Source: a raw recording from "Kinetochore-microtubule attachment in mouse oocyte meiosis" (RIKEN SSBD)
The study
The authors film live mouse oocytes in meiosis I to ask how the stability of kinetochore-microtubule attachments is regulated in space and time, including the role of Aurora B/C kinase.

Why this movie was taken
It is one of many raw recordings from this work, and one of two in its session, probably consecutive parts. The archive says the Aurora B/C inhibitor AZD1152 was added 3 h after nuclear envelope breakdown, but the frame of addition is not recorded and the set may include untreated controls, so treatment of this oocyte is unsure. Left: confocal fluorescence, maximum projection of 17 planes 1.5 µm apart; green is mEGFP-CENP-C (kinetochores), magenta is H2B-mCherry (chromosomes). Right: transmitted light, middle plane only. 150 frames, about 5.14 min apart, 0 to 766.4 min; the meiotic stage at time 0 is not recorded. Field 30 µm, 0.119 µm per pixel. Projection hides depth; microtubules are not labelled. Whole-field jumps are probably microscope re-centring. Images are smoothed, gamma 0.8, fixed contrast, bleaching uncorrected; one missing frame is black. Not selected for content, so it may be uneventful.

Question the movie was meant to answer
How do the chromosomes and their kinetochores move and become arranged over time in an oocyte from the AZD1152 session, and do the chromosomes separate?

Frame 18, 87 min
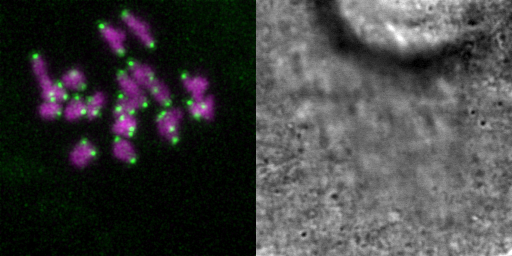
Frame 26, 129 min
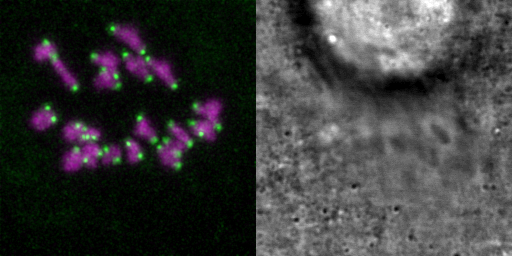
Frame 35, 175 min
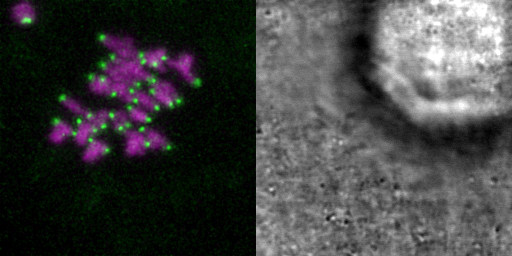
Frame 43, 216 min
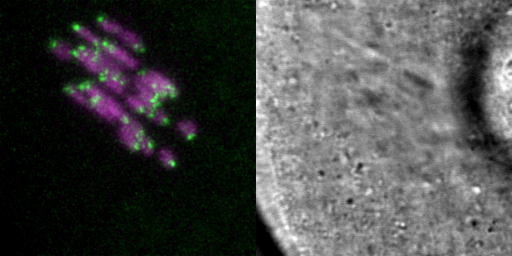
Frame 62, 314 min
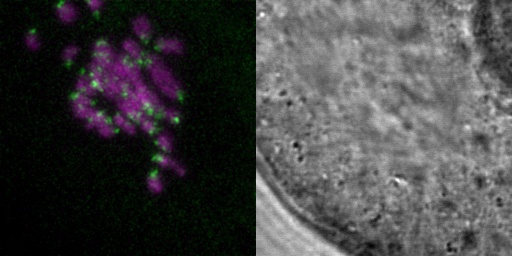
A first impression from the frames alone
Polar body extrusion reverses and the two chromosome sets rejoin within about 10 to 20 min. Seen: at 231 to 237 min one kinetochore-rich group lies in a cortical bulge, bridged by chromatin to the other. By 242 min there is a single cluster beside a crumpled cortex, and no polar body is visible later. The notes report little loss of total H2B or CENP-C signal. Known: oocytes with disrupted Aurora B/C can begin extrusion and retract it. Inference: a ring that cannot hold, or a bridge that springs the sets back together, could drive the return. The speed favours elastic or cortical recoil over slow microtubule transport. Treatment of this oocyte is unknown.

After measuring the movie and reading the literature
A failed polar body takes its chromosomes back
In this mouse egg cell, about half of the chromosome signal began to be pushed out into a small bulge, but the bulge collapsed and no separate polar body remained in view, as papers already describe for eggs in which Aurora B and C kinases are blocked.

Two tests this claim needs could not be run: an untreated control, and depth-resolved tracking with membrane, ring or spindle markers. Cause and mechanism are therefore inference.

What is seen: this oocyte enters anaphase at about 216-231 min. By frame 46 the chromosomes form two sets of almost equal H2B signal (51/49 %), 9.3 µm apart in projection, and the outer set overlies a cortical bulge. Two frames later the cortex is crumpled and the chromosomes form one compact body. No polar body appears in later frames, and projected H2B does not stay halved. Chromosome counting is too coarse to add support; in the second oocyte the late counts fall back to 20.

The reader's timing needs correcting. At frames 50-54 two near-equal masses are visible again, 6.8 down to 4.9 µm apart, at every threshold tried; the waist fades at frame 55, about 45 min after greatest separation. The waist measure alone also fires in 1 of 134 other frames here and 10 of 120 in L13, so the sequence, not one frame, carries the claim. Projection may have produced the compact look of frames 48-49: area and projected H2B dip and recover. Brightest pixels stay flat, which favours overlap, but median intensity rises, so this is unresolved.

The other oocyte that reaches anaphase, L13, shows the same course: bulge, two masses, one disc, two masses, one body, scattered chromosomes. At its disc stage projected H2B is halved for one frame, so overlap or lost depth is likely. That makes 2 of 2 oocytes, from one session. The two part-1 movies stop before anaphase and cannot test it.

Failed cytokinesis fits best. Aurora B/C inhibition is the probable cause from the session's drug, off-plate chromosomes and literature, not from a comparison made here. Recoil is not favoured: about 0.5 µm per minute, averaged over 5 min samples in projection, does not single it out.

The finding is known. PMC3937256 states that oocytes with AURKB and AURKC both blocked first extrude polar bodies, then retract them, with a movie, and compares them with AZD1152. PMC4534787 reviews failed meiosis I cytokinesis and polyploid oocytes after kinase-dead Aurora-C. The source paper could not be opened; only its abstract was read. The only possible remainder, the staged return, may be a projection effect. Low interest.

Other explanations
(1) Recoil by a chromatin bridge or cortex (reader's mechanism), as main driver about 15 %: for, masses joined in projection at 45-47. Against, projected blur could join them; 9.3 to 3.9 µm in about 10 min is about 0.5 µm/min, a projected average limited by 5 min sampling, and it does not single out recoil; the masses reappear afterwards. Not tested.
(2) Axis tilt into depth making frames 48-49 look merged, about 60 % that it contributes: for, projected area falls 81 to 58 µm2 and returns to 100 within two frames; projected H2B dips; brightest-pixel intensity stays flat (0.70-0.72 at frames 46-49), whereas real packing might raise it; L13 frame 36 behaves alike. Against, median intensity rises (0.31 to 0.43) and frame 49 remains compact. The tests do not separate the two. It does not explain away the final merge or the missing polar body.
(3) Polar body completed but outside field or depth, about 5 %: against, no lasting H2B halving and two equal masses together at 50-54; the chromosome counts are too coarse to add to this.
(4) Light or handling damage, about 10 % as main cause: not excluded without a control.

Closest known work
PMC3937256 (opened, passages read), the nearest: mouse oocytes with dominant-negative AURKC, which blocks AURKB and AURKC, 'initially extruded PBs, but then retracted them' (about 95 % failed; Fig 6A, 8A, Movie S4, H2B-mCherry every 20 min); said to be reminiscent of ZM447439 and AZD1152; 100 % polyploidy. Same: mouse, meiosis I, begun then retracted polar body, live H2B imaging. Differs: mutant instead of late drug; 20 min sampling; no kinetochore label in the passages read. Left as new: at most the brief reappearance of two masses before the final merge, which projection may produce.
PMC4534787 (opened, passages read): review; kinase-dead Aurora-C gives failed meiosis I cytokinesis and polyploid oocytes, partly reproduced by high-dose AZD1152.
PMC2903667 (Yang et al. 2010): not available, cited by PMC3937256 as the earlier report of retraction; not read.
PMC3878103, PMC10979585: abstracts in search results only; other perturbations of polar body extrusion.

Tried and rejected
Permanent loss of half the chromosomes: not supported by H2B over time or the two equal masses at 50-54. Counting 40 dyads: failed, undercounts a known 20 and L13 late returns to 20. Intensity test of tilt against real packing: inconclusive (brightest pixels flat, median up). Waist as a stand-alone detector: rejected, 11 hits in 254 other frames of the two part-2 movies and 1 of 32 in part-1. Speed as evidence for recoil: rejected. Splice, repeat, H2B saturation: none found. Long-axis fits in scattered frames (40, 44, 60) pick outlying chromosomes and were not used.

